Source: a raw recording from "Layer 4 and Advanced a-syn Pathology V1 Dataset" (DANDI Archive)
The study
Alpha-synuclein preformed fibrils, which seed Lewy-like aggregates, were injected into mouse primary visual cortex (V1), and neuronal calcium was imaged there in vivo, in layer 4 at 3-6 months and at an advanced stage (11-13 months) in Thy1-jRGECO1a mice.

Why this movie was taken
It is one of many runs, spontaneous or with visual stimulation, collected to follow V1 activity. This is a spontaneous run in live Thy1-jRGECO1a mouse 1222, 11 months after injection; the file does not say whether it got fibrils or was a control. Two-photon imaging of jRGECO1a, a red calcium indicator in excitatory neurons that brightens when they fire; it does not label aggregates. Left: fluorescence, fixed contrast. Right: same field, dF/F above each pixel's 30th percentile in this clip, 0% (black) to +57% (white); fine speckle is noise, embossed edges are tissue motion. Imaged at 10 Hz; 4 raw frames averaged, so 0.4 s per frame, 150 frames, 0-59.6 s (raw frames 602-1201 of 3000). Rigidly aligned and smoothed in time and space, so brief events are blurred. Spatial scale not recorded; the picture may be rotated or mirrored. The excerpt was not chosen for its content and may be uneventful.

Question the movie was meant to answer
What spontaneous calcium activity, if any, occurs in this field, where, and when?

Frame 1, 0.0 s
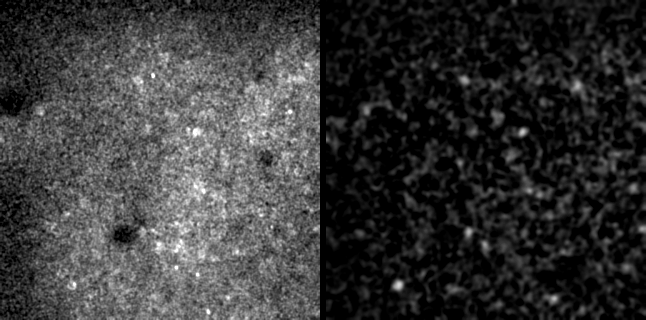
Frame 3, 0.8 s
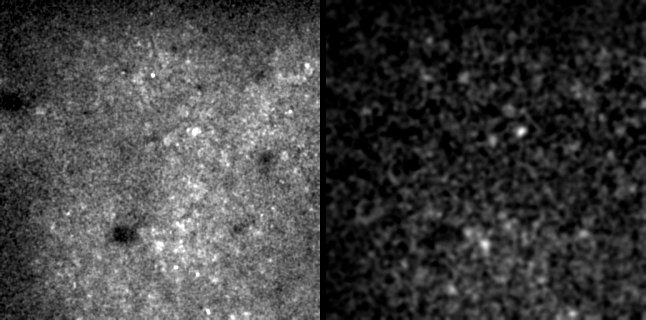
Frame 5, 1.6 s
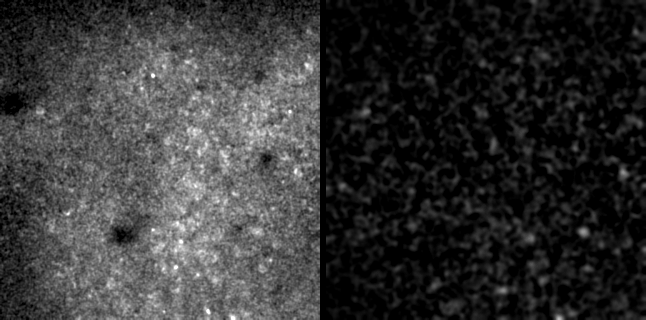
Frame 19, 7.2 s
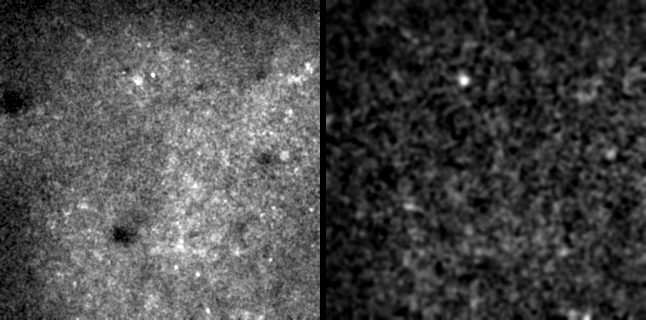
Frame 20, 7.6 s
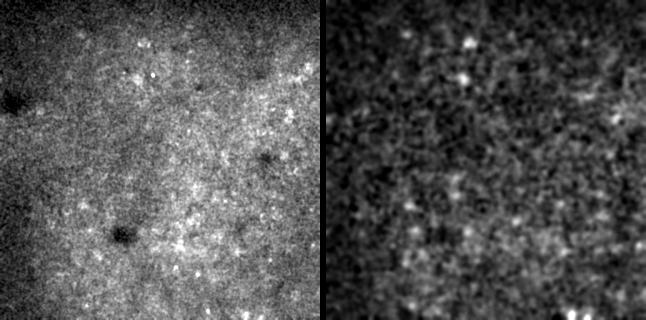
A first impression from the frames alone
The same site lights up just before or at the start of successive neuropil rises. Seen: what looks like the same position is active at 6.8-7.6 s (faint from 6.4 s), as the first large rise starts, and at 28.4-28.8 s (faint from 28.0 s), as the second starts. It has faded by 29.6 s while the neuropil keeps climbing. It is also above baseline at 0.0 s, before the small 0.8 s rise, and weakly at 44.0 s with a faint neuropil rise. The notes described these bursts separately and did not link them. Inference: this may be a cell or process that leads the shared drive, for example one sensitive to arousal or movement onset, or an early member of a recurrent ensemble. It is not shown to trigger anything. With few events and many sites, a coincidence or an axial shift at movement onset could give the same pattern.

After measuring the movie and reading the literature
Cell flashes as shared activity rises, perhaps by chance
One spot, probably a nerve cell, in a mouse's visual cortex brightened just before or at the start of both large field-wide rises in activity, but clearly came first only once, missed three smaller rises, and cannot be called a leader from two examples.

The tests that would decide this, the full 3,000 frames, behaviour and stimulation, cannot be run here. What can be said is narrower than the first reader's idea. A single cell-sized body brightens just before or at the start of 2 of 2 large field-wide rises, and clearly first in only 1.

The flashes are real. At pixel 137,80 the signal reaches 60% above baseline at 7.2 s and 65% at 28.4 s, from the same body within about 1.3 px, with a soma-like shape. None of 2,000 random patches matched it. In-plane movement was small, and the image pattern changed only later. A neighbouring speck dimmed at 28.4 s, and depth was not measured.

The half-rise precedes the field's by about 1.1 s and 0.7 s. But frame averaging and smoothing, with a brief cell flash set against a slow field ramp, make simultaneous onsets look up to 0.9 s apart at the foot and 1.2 s at half-height. That covers rise 2. Rise 1's foot lead of 1.5 s is larger and stands.

The site does not announce rises in general. Nothing comparable occurs at the 33.6, 47 and 57 s rises, so it accompanies 2 of 5 uncensored rises above 4%. It also fires at 14.4 and 19.2 s with no comparable rise, and at 44.0 s with a tiny one; an event at 0.0 s before the 0.8 s rise is cut off.

With 142 active sites, shuffling yields one or more sites preceding both large rises in 35-71% of trials. Correlation with the field's rate of change gives corrected P = 0.55. Averaging over three or five rises gives 0.28 and 0.73, and requiring at least 0.8 s of lead gives 0.57. Against this, by amplitude at the two large rises the site ranks first, corrected p 0.017-0.068 across six windows chosen after the fact. A leader planted artificially before two rises was not detected (p 0.147), so failure to find a leader is weak evidence too.

None of the four other movies shows this field. Their best sites at their own two largest rises do not beat chance (corrected p 0.08-0.22).

The ordinary reading is a spontaneously active neuron whose two largest events met the start of two shared rises, by chance or loose coupling (inferred). An early state-linked responder remains possible; a trigger role has no support. The record does not report it, and no source paper was found. The nearest known result is burst-leading neurons in cultured cortex; what is left as new is one unproven candidate in living V1.

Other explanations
1. Early responder to arousal or movement onset (about 15%). For: 1 clear lead of 2 large rises and amplitude rank 1 of 142. Against: missing at 3 smaller rises, fires without rises; no behaviour data.
2. Early recurrent-ensemble member or trigger (about 3%). Peak order of sites active in both windows was not significantly repeated (Spearman 0.23, P 0.18, n 35; 0.30, P 0.13, n 27; positive but weak). One other site preceded both rises, only at the lowest threshold. Causality untested.
3. Axial shift or motion (about 2%). Residual in-plane shift was about 0.3 px or less at 5.6-6.8 and 28.0-28.8 s; 0.4 px locally at 7.2 s. Pattern correlation stayed at 0.77-0.78 before falling to 0.73-0.75 on the plateaus. Against my reading: the nearby bright speck dimmed at 28.4 s (61, usually about 70), and its centre is saturated, so it is a weak focus monitor. Depth was not measured.
4. Noise: rejected. Processing: cannot create the flashes, but can create rise 2's apparent lead.

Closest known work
PMC3704672 (opened; nearest): 'major burst leader' neurons in cultured rat cortex consistently fire first in network bursts. Same idea; differs in being electrode cultures, 1,000 bursts in the example and stimulation tests, against two large rises here.
PMC5519560 (opened in part): V1 neuropil is highly coherent across the field and cell-to-cell correlations are weak. Fits the field-wide rises; no leader cells in the passages read.
PMC8643497 (opened in part): awake S1, 9 months after striatal PFF, raised spontaneous and whisking-linked activity. Related model; different area, no cell leading neuropil in the passages read.
PMC8376248 (abstract only): spontaneous V1 ensembles, some lasting weeks.
PMC6181368 (abstract only): Thy1-jRGECO1a lines.
Left as new: only a candidate in vivo V1 example, not established.

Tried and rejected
Field match to the two same-mouse runs, with flips and 180-degree rotation: none; scale and depth differences not tested.
Motion and landmark checks: no cause found for the flashes, with the speck caveat under rivals.
Uniform light leak as the field rise: rejected; the rise grows with base intensity (about 3 to 12 units).
Repeated recruitment order: not significant.
Lead-window correlation: rank 1-2 of 142, own-shift p 0.027, but its best lag of about 2.4 s mainly reflects a brief flash against a 3-4 s plateau.
Surround subtraction making the fall during the rise: rejected; the raw ROI also falls.
Post-hoc windows, more rises, planted leader, smoothing simulation and other-movie amplitude test: a check.

